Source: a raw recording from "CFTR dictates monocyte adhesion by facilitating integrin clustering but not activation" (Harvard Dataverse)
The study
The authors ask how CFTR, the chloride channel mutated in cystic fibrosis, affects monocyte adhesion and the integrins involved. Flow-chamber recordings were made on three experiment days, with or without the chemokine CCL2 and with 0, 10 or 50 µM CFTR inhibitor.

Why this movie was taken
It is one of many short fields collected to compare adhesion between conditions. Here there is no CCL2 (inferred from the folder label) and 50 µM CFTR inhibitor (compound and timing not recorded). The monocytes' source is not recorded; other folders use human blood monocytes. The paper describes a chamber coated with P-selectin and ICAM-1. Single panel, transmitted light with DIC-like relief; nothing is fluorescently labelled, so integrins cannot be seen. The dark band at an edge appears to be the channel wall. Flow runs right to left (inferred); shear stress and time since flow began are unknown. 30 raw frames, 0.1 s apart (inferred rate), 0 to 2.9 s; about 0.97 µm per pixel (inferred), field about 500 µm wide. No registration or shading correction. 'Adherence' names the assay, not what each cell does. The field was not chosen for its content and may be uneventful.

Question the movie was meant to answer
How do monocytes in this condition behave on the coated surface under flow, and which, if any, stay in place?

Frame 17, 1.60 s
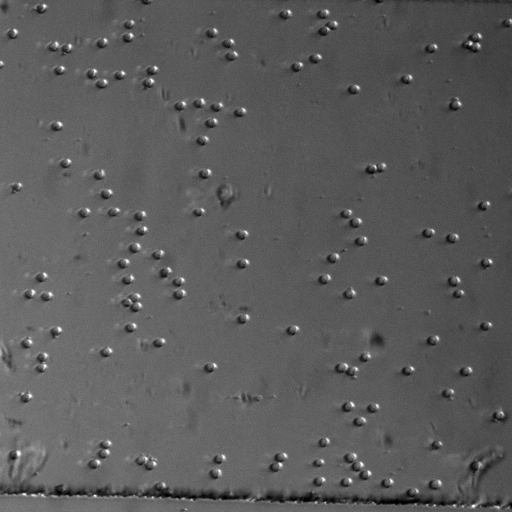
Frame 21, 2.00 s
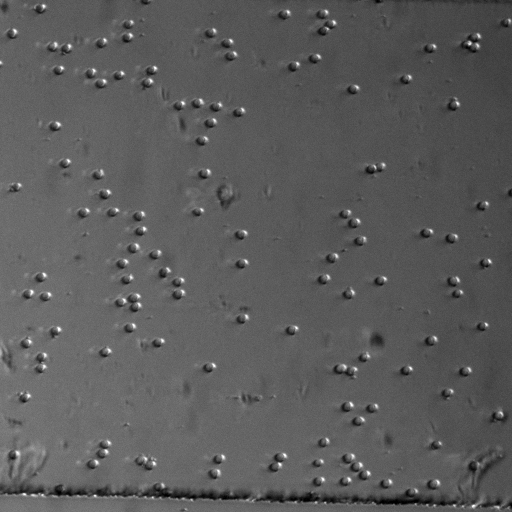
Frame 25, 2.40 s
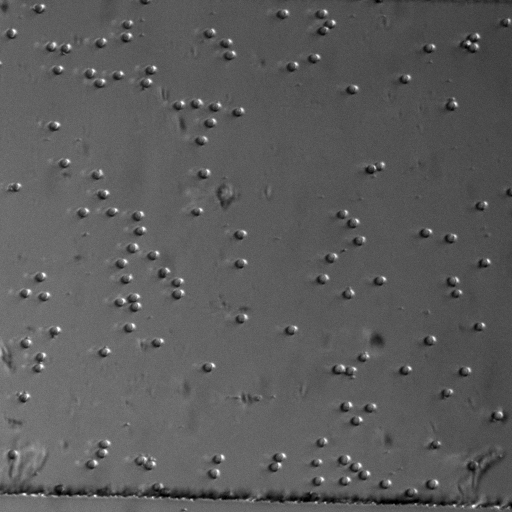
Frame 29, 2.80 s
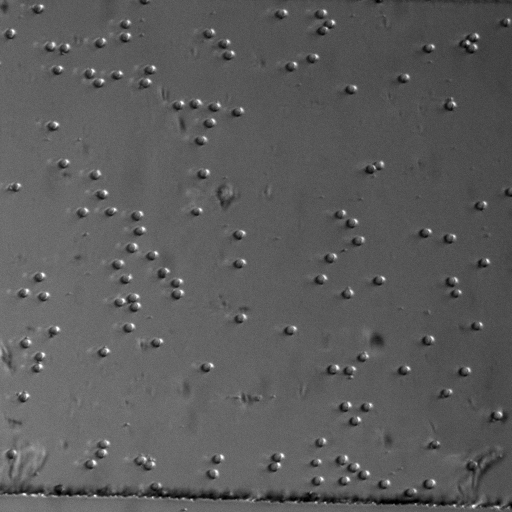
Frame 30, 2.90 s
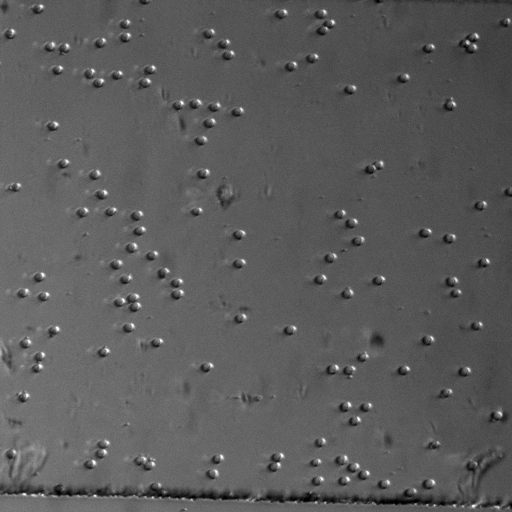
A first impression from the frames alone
Slipping monocytes drift sideways into a neighbour's streamline, forming in-line rows. Seen: in each group the faster cell also moves a few µm across the flow and ends nearly in line with a neighbour. In the row, the slipping cell drifts wallward and ends about evenly spaced between two others. The pair's leading cell swings from oblique to directly downstream of its partner before separating. The triad's upstream cell drifts away from the wall, into the leading cell's lane. The two nearby drifts are in opposite directions, so stage drift or an oblique flow does not explain them. Established: held cells disturb near-floor flow, and rolling leukocytes can line up along the flow in other assays. Inference: flow around held neighbours may steer weakly bound cells into rows. The touching pair is a counterexample, because its upstream cell moves out of line. Offsets are approximate readings from contact sheets and there are only three cases.

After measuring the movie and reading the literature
Creeping monocytes drift sideways according to neighbours' positions
Monocytes creeping along a coated surface under flow also drift sideways: in about three-quarters of the cells counted, a cell just downstream of its nearest neighbour moved into that neighbour's lane and a cell just upstream moved out of it, which matches how flow bends around a held object, and the two effects did not, overall, gather the cells into rows.

Monocytes in this chamber creep downstream about 6 µm in 3 s, with occasional slips above 10 µm. The first reader noticed that three slipping cells also moved sideways and ended in line with a neighbour. That is correct: 3.1, 3.7 and 2.9 px across the flow, against tracking noise of 0.1 px, while fixed features stayed still. With the touching-pair counterexample they are the four largest sideways moves of 118 cells.

The interpretation needs changing. Across six movies, drift toward the nearest neighbour is at chance, 217 of 416. Split by position, a rule appears. If the neighbour lies upstream, the cell moves into its lane in 140/189; if downstream, in only 39/147. Excluding neighbours closer than 12 px leaves 106/140 and 31/103, so contact is not required. The row and pair cases are cells downstream of a neighbour. The touching-pair counterexample is an upstream cell sliding off its partner. In the triad, the formula gives the right direction through a third cell ahead, but only about a third of the distance.

The reversal is what slow viscous flow around a held object near a wall should produce: streamlines part ahead of it and close behind. An obstacle-flow formula with no fitted amplitude correlates with drift in all six movies (pooled rho 0.44), while an attraction-only version does not (0.04). Resampling spatial blocks gives rho 0.37 to 0.48, and shifting the neighbour map within each movie gives zero. The movies are raw frames, without projection or averaging. Synthetic straight-moving cells show no tracking bias. The excerpt is short: 3 s at one place cannot show whether rows build up over minutes.

Rows are not the net outcome here. In close pairs a faster leader closes the gap and a faster rear cell opens it, cancelling to -0.04 ± 0.17 px; similar-speed pairs at 12-16 px do close slightly.

Evidence against: a quarter of cells break the rule, about 80% of variance is unexplained, the largest moves exceed prediction, upstream cells in the main movie have little mean effect, abreast pairs separate unexpectedly, shielding is weak, and the rotated placebo is not fully null. Sideways drift merely scales with forward motion, so I do not claim it belongs to slips.

The pattern is counted; the cause is inferred. Flow was not imaged, shear is unknown, there are no beads, and all movies are from one day. The effect appears with and without inhibitor and with CCL2, so it says nothing specific about CFTR. The source paper's body was unavailable. PMC3281875 is the nearest opened work; the sideways rule is what remains new, subject to an early-2000s modelling literature recalled but unchecked.

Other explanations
(a) General gathering into rows (the first reader's headline): not supported as a rule, under 5%. Net change in lane offset -0.04 ± 0.17 px (74 pairs under 12 px) and -0.10 ± 0.12 px (142 pairs, 12-16 px). Under 12 px, offsets close when the leader is faster (-1.36 px, n=18) and open when the rear cell is (+0.68, n=17); at 12-16 px -0.39 (n=39) and +1.27 (n=26). In its favour: similar-speed pairs at 12-16 px close (-0.42 ± 0.15 px, 73% of 77) and 16-20 px pairs lean toward closing (-0.18 ± 0.12). Beyond 16 px the speed dependence is absent or reversed (rear faster -0.19 and -0.29). Three seconds cannot exclude slow alignment.
(b) Bonds or membrane tethers pulling cells together: predict attraction on both sides; upstream cells move away in 108/147. Under 5% as main cause; may add in touching pairs.
(c) Contact and rolling around one another: cannot explain 106/140 and 31/103 at 12 px or more, but probably adds to the largest moves. About 40% as a contributor.
(d) Stage drift, oblique flow or field-wide shear: fixed features still; raw main-movie drift still gives rho 0.40; other-movie neighbours give rho -0.06 (p 0.07) and shifted neighbours 0.00. Under 2%.
(e) Tracking bias from overlapping relief halos: synthetic bias 0.007 and -0.009 px. Under 2%.
(f) Uneven coating or random bond placement: likely supplies most remaining variance; does not predict the upstream/downstream reversal.

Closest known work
Nearest opened: PMC3281875, side-view particle velocimetry and simulation around an adherent neutrophil and a tumour cell. Same: a held cell disturbs near-wall flow, the effect depends on relative position, moving cells are captured on its downstream side, drag drops in close pairs. Differs: vertical plane, two cells, no sideways displacement in the surface plane in the passages read. Left as new: the in-plane upstream/downstream reversal counted over hundreds of already bound cells, and its match to an obstacle-flow formula.
PMC7400106 (opened): maps of adhered bacteria testing hydrodynamic blocking; no shadow found. Concerns where cells land, not how bound cells move.
PMC4928115 (abstract only): neutrophil microjumps on P-selectin when a tether breaks; single cells, no steering.
PMC3110418 (abstract only): sideways rolling on asymmetric receptor patterns; cause is the pattern.
From memory, not found here (a lead only): King and Hammer 2001, multiparticle adhesive dynamics and hydrodynamic recruitment of rolling leukocytes, possibly nearer than any above. Searches 13, 14, 21, 22, 23, 25, 26, 29 and 30 found no measurement of this drift.

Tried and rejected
- Toward-any-neighbour test: null in every distance band; attraction-only predictor: null.
- Net row formation from pair offsets: null overall, with exceptions under rivals.
- Drift specific to slips: withdrawn; it only scales with forward motion.
- Shielding slows in-line cells: weak.
- Not runnable here: beads, dilute cells, flow reversal, imaged flow, known shear.
- Dense movies have more broken tracks; only cells tracked for at least 80% of frames and moving > 1 px were used.
- A check failed on a syntax error and produced nothing.

